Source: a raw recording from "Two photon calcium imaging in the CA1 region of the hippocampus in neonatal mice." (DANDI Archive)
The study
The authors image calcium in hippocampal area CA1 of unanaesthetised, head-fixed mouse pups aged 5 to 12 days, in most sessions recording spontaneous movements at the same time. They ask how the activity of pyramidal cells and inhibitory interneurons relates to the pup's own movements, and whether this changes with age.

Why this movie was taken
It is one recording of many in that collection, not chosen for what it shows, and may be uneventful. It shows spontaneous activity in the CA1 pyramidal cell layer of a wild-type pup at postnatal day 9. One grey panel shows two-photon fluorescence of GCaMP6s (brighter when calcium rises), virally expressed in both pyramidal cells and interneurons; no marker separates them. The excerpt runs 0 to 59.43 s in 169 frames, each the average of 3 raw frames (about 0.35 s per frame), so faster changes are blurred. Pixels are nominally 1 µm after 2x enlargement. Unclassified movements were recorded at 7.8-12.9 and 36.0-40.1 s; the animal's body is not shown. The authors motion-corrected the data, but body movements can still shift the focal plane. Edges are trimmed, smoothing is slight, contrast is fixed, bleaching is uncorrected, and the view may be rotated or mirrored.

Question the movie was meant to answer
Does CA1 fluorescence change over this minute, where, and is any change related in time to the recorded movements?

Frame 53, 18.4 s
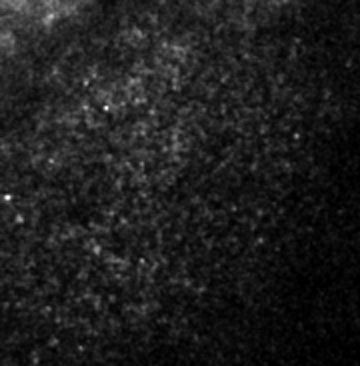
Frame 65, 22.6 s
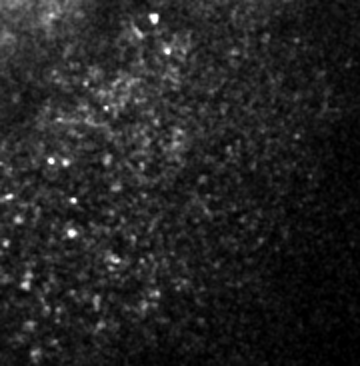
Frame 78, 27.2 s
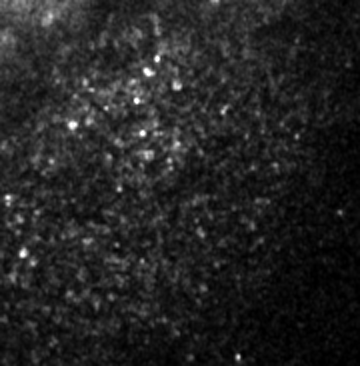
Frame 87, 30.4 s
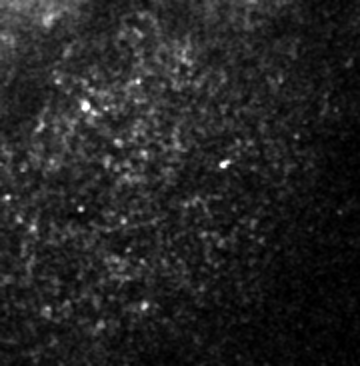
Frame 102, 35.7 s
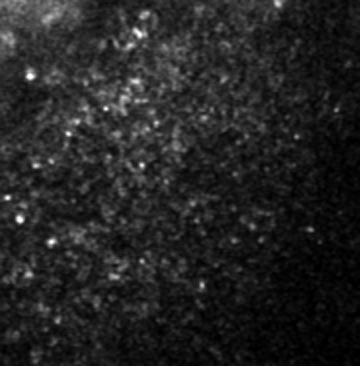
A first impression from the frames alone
An edge cell reaches a plateau in the wake of both movements while the layer is silent. Seen in frames: a spot that is dim at rest is strongly bright around 15.2 s, about two seconds after the first movement ended, and again from 40.7 s to about 45.6 s, just after the second. Both plateaus fall in the layer's quietest stretches. Inference: it could be an interneuron that sustains the quieting, a cell released from inhibition, or a cell driven by movement offset. The second plateau is much longer than the usual decay of about a second, suggesting repeated firing. It lies at the trimmed border and looks stretched during both movements (8.8 and 37.1 s), so an edge or depth effect must be excluded.

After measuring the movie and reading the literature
One cell lights up in post-movement quiet
In a nine-day-old mouse pup, one hippocampal cell brightened strongly after each of two body movements while most others were dark, but with so many cells to choose from, such a match can arise by chance.

First, what failed or could not be tested. The idea that this cell responds to movements ending rests on 2 of 2 ends in one movie. Letting any of 87 repeatedly active spots be the chosen one, a match this good arises in 15% of time-shifted controls (11-18% across thresholds). Of five other movies none gave a convincing repeat. Cell type and the rest of the session could not be tested.

What is seen is solid. The CA1 layer brightens in waves, peaks at 8.8 and 37.1 s within the two movements, and is nearly dark from about 13 to 18.7 s and 40 to 44.5 s. One small, always-visible spot at the left margin brightens strongly at 14.9 and 40.7 s; in difference images it is by far the largest change, though a few weaker spots also fire after the first movement.

An artefact is unlikely. Lateral shift is at most 0.1 px and a steady neighbour gains 10-13 units while the target gains 172-182. Decays of 1.6 and 2.4 s suit GCaMP6s. Against this, two other static spots were still below rest brightness just before the second event, so focus may have been returning; but the target doubled its rest level. The three-frame averaging cannot create events of many frames; it only hides fast structure. Display clipping flattens the peaks. Showing 507 of 12,500 raw frames leaves only two movement ends and could create the apparent association. The trimmed edge cuts the spot's left rim but not its centre.

The description needs trimming. Only the second event is sustained (half-width 2.5 s, above the 95th percentile of 279 events); the first is an ordinary transient of 1.4 s. The stretching during movement is real, with a neighbouring process 4-5 px away; small rises at 9.2, 22.6 and 58 s centre there, though the core also rises 2.0-2.6 SD at two of them. So the cell is not certainly silent when the layer is active. The finding that it alone fired only in quiet bins (1 of 87, p=0.02) depends on ROI and threshold.

The cell did not start the silence: the layer was already at base before each event. The source paper counts immobility-associated cells and dates their rise near P9; a review reports rest-active CCK basket cells in adults.

Conclusion: one real cell, two events in lulls; a cause in movement ending, release from inhibition or inhibition of the layer is untested or unsupported. Most likely sparse firing at rest.

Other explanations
(1) Cell driven by movement end or active at rest (interneuron or released from inhibition), 20%: fits 2 of 2 ends; against: n=2, latencies 2.0 and 0.6 s from the end, selection-corrected P 0.11-0.18. (2) Inhibitory cell causing the silence, 3%: 0 of 2 silences began after its event; the layer was at base by about 13 and 40.3 s, before 14.9 and 40.7 s, and other silences lack it. Prolonging a silence is untested. (3) Edge, focus or motion artefact, 4%: lateral shift, neighbour and decay argue against; depth cannot be measured directly, and two static spots were still below rest level just before event 2. (4) Unhealthy or overfilled cell, 10%, not exclusive of the others: persistently bright small spot; full recovery argues against.

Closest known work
Nearest opened: PMC9363116, same dataset; counts immobility-associated cells, which grow with age; differs in being a session statistic, with no movement-end alignment in passages read. PMC11554531 (review, opened) summarises Dudok et al. 2021 (PMC7979482, not accessible): adult CCK basket cells silent in locomotion, active at rest. Differs: adult, identified cells. PMC7486410 (opened): early-born GABA cells activated in locomotion, correlated with synchrony; opposite behaviour. PMC6428725 (opened): adult oriens interneurons, running and immobility; no such cell in passages read. Left as new: only one unidentified pup cell with two events.

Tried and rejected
'Both are plateaus': rejected for event 1. Movement-end specificity: uncorrected shift p=0.026 did not survive selection, 0.11-0.18. Quiet-only firing: sensitive to ROI and threshold. The detector split the target into two peaks; the one at (194,12) had 8 onsets, including movement times, and its rises map to a neighbour at x=11. Border and motion: rejected for the two events, accepted for the stretching. Core decay fits unreliable because of clipping. Script error in a check. Searches (15-17, 20-22, 24-26) found nothing closer. Not run: full session, cell-type marker, raw unclipped data (unavailable here).

